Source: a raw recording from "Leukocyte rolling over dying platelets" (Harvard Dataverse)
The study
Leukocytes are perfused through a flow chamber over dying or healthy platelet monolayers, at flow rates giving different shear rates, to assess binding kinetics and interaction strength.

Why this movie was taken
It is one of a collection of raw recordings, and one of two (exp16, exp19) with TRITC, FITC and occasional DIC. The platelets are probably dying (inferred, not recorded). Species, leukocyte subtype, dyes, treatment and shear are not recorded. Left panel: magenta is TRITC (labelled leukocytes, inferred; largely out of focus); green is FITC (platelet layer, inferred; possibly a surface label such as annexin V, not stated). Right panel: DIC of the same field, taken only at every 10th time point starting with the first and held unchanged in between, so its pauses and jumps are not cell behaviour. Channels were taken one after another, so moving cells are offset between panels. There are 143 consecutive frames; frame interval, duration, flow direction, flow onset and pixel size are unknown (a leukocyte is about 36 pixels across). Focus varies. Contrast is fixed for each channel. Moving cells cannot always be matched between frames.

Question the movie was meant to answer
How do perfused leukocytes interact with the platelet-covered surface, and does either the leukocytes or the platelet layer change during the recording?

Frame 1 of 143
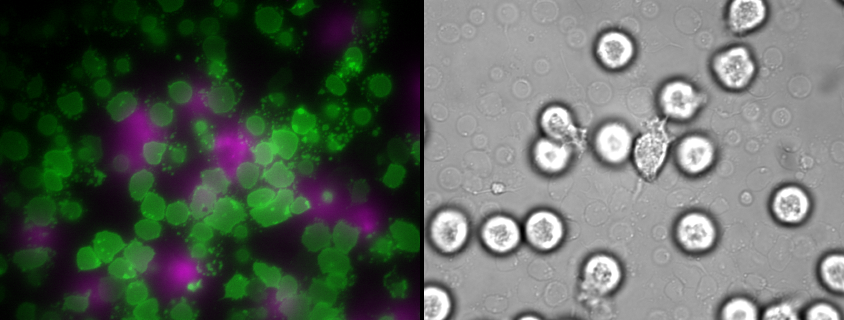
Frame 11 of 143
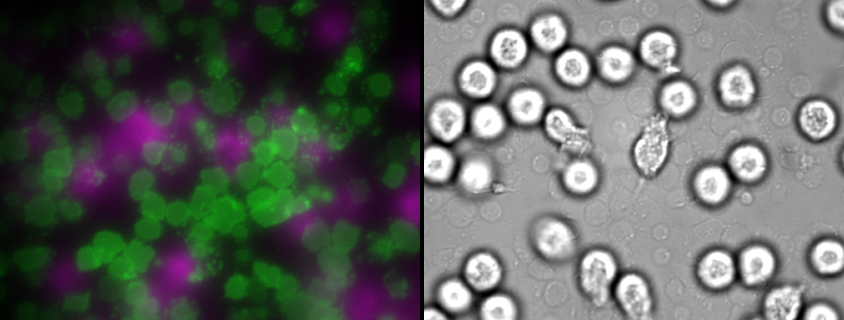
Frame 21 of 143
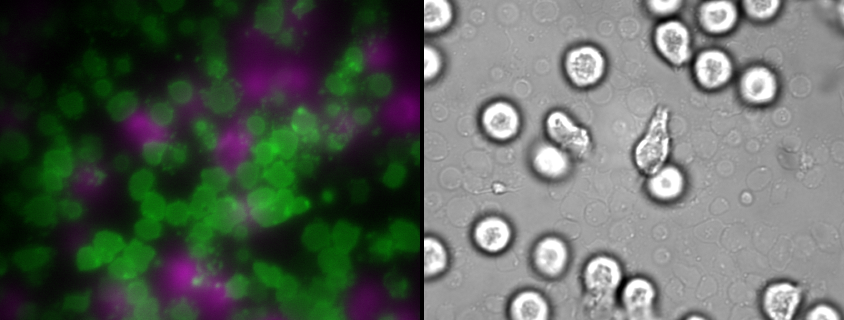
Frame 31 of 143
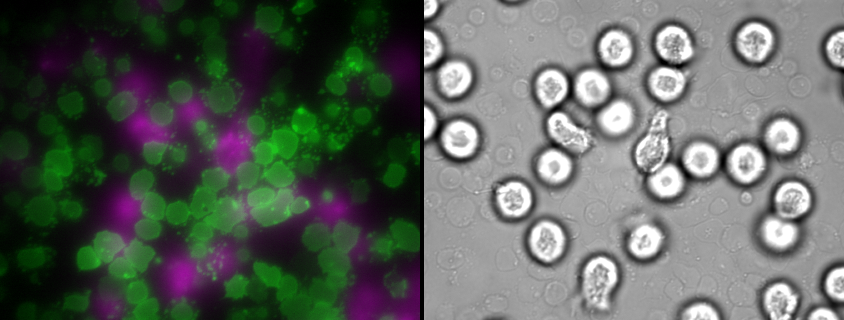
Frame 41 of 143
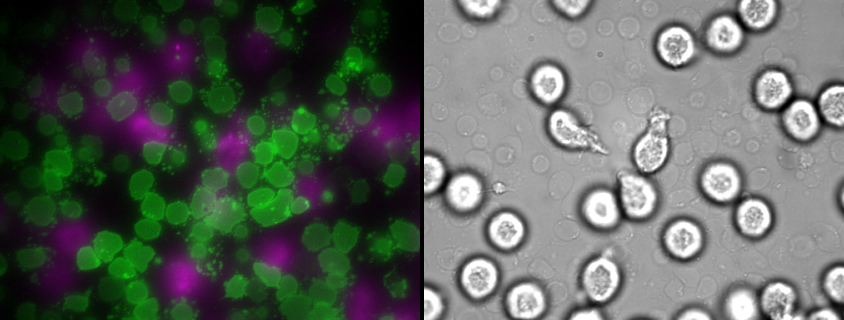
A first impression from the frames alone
A crawling leukocyte appears to clear one platelet from an otherwise stable layer. Frames show the cell change from tapered to a broad fan and advance most of a cell diameter toward its frayed side. The one platelet under that margin goes from an even FITC disc to a crescent, then spots, then almost nothing (about 61-124), while neighbours keep their signal. Flow erosion or bleaching should not pick out one platelet in step with a cell margin. Monocytes are known to take up phosphatidylserine-exposing platelets. Unexplained: no matching bright FITC cargo is seen inside the cell afterwards, so engulfment with acid quenching, shredding with wash-away, and label stripping all remain open.

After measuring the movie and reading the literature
Platelet signal vanishes under one crawling leukocyte
As one leukocyte held on a layer of platelets spread and crept forward, the labelled signal of one fragmenting platelet and several specks around it mostly disappeared, roughly from the leukocyte's side outward, while a larger platelet beside it under the same cell kept its signal; where the material went was not seen.

What cannot be decided comes first. This is one clear event at one of three long-held leukocytes in one movie, and no available measurement tells uptake from peeling or label loss.

A tapered leukocyte near the centre spreads into a ragged fan and creeps about one cell diameter toward its ragged side. In its path is a small platelet already fragmented at frame 1, a ring-like core with satellite specks. The upper, leukocyte-side specks fade first (half-loss at frames 74 and 91), the core opens from ring to crescent to two dots, and lower specks follow (107-123). In-focus core signal falls about five-fold between frames 64 and 124. A touching platelet, also under the cell late in the movie, keeps its outline and specks.

The loss is real. Neighbours stay sharp, drift is under a third of a pixel, and control platelets keep 0.90-1.03 of their light. The association with held leukocytes is also real but modest: 12 of 125 specks lost in their footprints against 1 of 547 outside (shift p=0.002). It holds without the target site (shift p 0.0075-0.0225 across eight footprint choices), with only 3-6 losses inside against 1-4 outside.

Several results narrow the claim. Of six platelet objects well covered by held leukocytes, five survived, as did 113 of 125 specks. Leukocytes therefore do not generally clear this layer. I first thought fragmented platelets were the ones chosen; three other small covered objects kept 0.83-0.93, so that idea is withdrawn.

A diffuse FITC glow grows beside the vanishing core (25.6 to 42.1; field 15.6 to 17.8), as expected if material is lifted out of focus. But it recovers only about a quarter of the lost light. The far side of this cell also brightens slightly, and the second leukocyte gains a bright blob without a matching loss, so arriving debris could contribute. No cargo reaches the cell body.

Could processing have made this? The sheets are excerpts, but every FITC frame was measured. DIC is refreshed only every tenth frame and hides the covered platelet. The image is a downscaled widefield view, so lifting, quenching and washing away look alike. None of this makes one platelet vanish beside a sharp, spared one.

I infer contact-driven removal, by peeling or partial engulfment (0.75). The nearest opened paper shows monocytes engulfing antibody-coated platelets in suspension (PMC10702767). What remains new is the live sequence on a surface layer, with a spared neighbour. More events, confocal sections and a pH-insensitive label are needed.

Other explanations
1. Peeling or shredding with wash-away by flow, no uptake: about 0.35 (part of the 0.75). For: most light unrecovered; mobile debris seen from about frame 71. Against: a glow remains at the site; debris not traced to this platelet and appears before most of the loss.
2. Label stripped, quenched or degraded with the platelet left in place: about 0.15. For: the covered platelet cannot be seen in DIC. Against: specks go at different times, the core shrinks, the neighbour under the same cell is spared.
3. The platelet breaks up by itself as the cell arrives: about 0.09. For: it was fragmented at frame 1; n=1; its local FITC at (177,162) rose from 74 to 94 before falling. Against: specks outside held cells are seldom lost (1-7 of about 480-650, depending on footprint).
4. Shadowing, defocus, bleaching: about 0.01. Against: control platelets keep 0.90-1.03, neighbours sharp.

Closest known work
Nearest opened: PMC10702767 (passages): monocytes, not neutrophils, engulf antibody-coated platelets in whole blood, by pH-sensitive dye and flow cytometry. Same: leukocyte removal of platelets. Differs: suspension, antibody-driven, no imaging of a surface layer. Left as new: only the live sequence of one surface platelet losing its label under a held leukocyte beside a spared one.
PMC5504060 (opened, passages): endothelial cells put pseudopods around and digest activated phosphatidylserine-exposing platelets; annexin V blocks it. Differs: phagocyte is endothelium.
PMC11552338 (opened, passages): neutrophils crawling near thrombi in flow chambers with annexin V and DIC; similar assay, studies movement.
PMC3675111 (opened, passages): neutrophil adhesion to and migration across surface platelets; platelet fate not followed in the passages read.
PMC8998935 (opened, passages): review; event not described in the passages read.
PMC11838726, PMC6297748 (abstracts only): trogocytosis by macrophages; platelet vesicle binding to leukocytes.
From memory, not found here: neutrophil phagocytosis of activated platelets, and neutrophils ripping membrane from dying platelets. Leads only.

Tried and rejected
My earlier idea that fragmented or small platelets are the ones removed: withdrawn. Of 4 small (<300 px) covered objects only the target was largely lost; the other 3 kept 0.83-0.93.
Bleaching: median late/early FITC of 96 objects 0.98. Over the later baseline, contacted and uncontacted objects have medians 0.89 and 0.91; 2 of 81 uncontacted objects also fall below 0.85, so mild loss is not specific, only the 0.54 of the target.
The object at (197,276) as a second clearing event: not kept; it goes at about frames 27-45, before the later baseline, and may be debris.
Lifting as a full account of the light: rejected (about a quarter recovered).
Transfer to the cell body: not seen.
Glow as proof of uptake: not kept, because of the blob and far-side gains without matching loss.

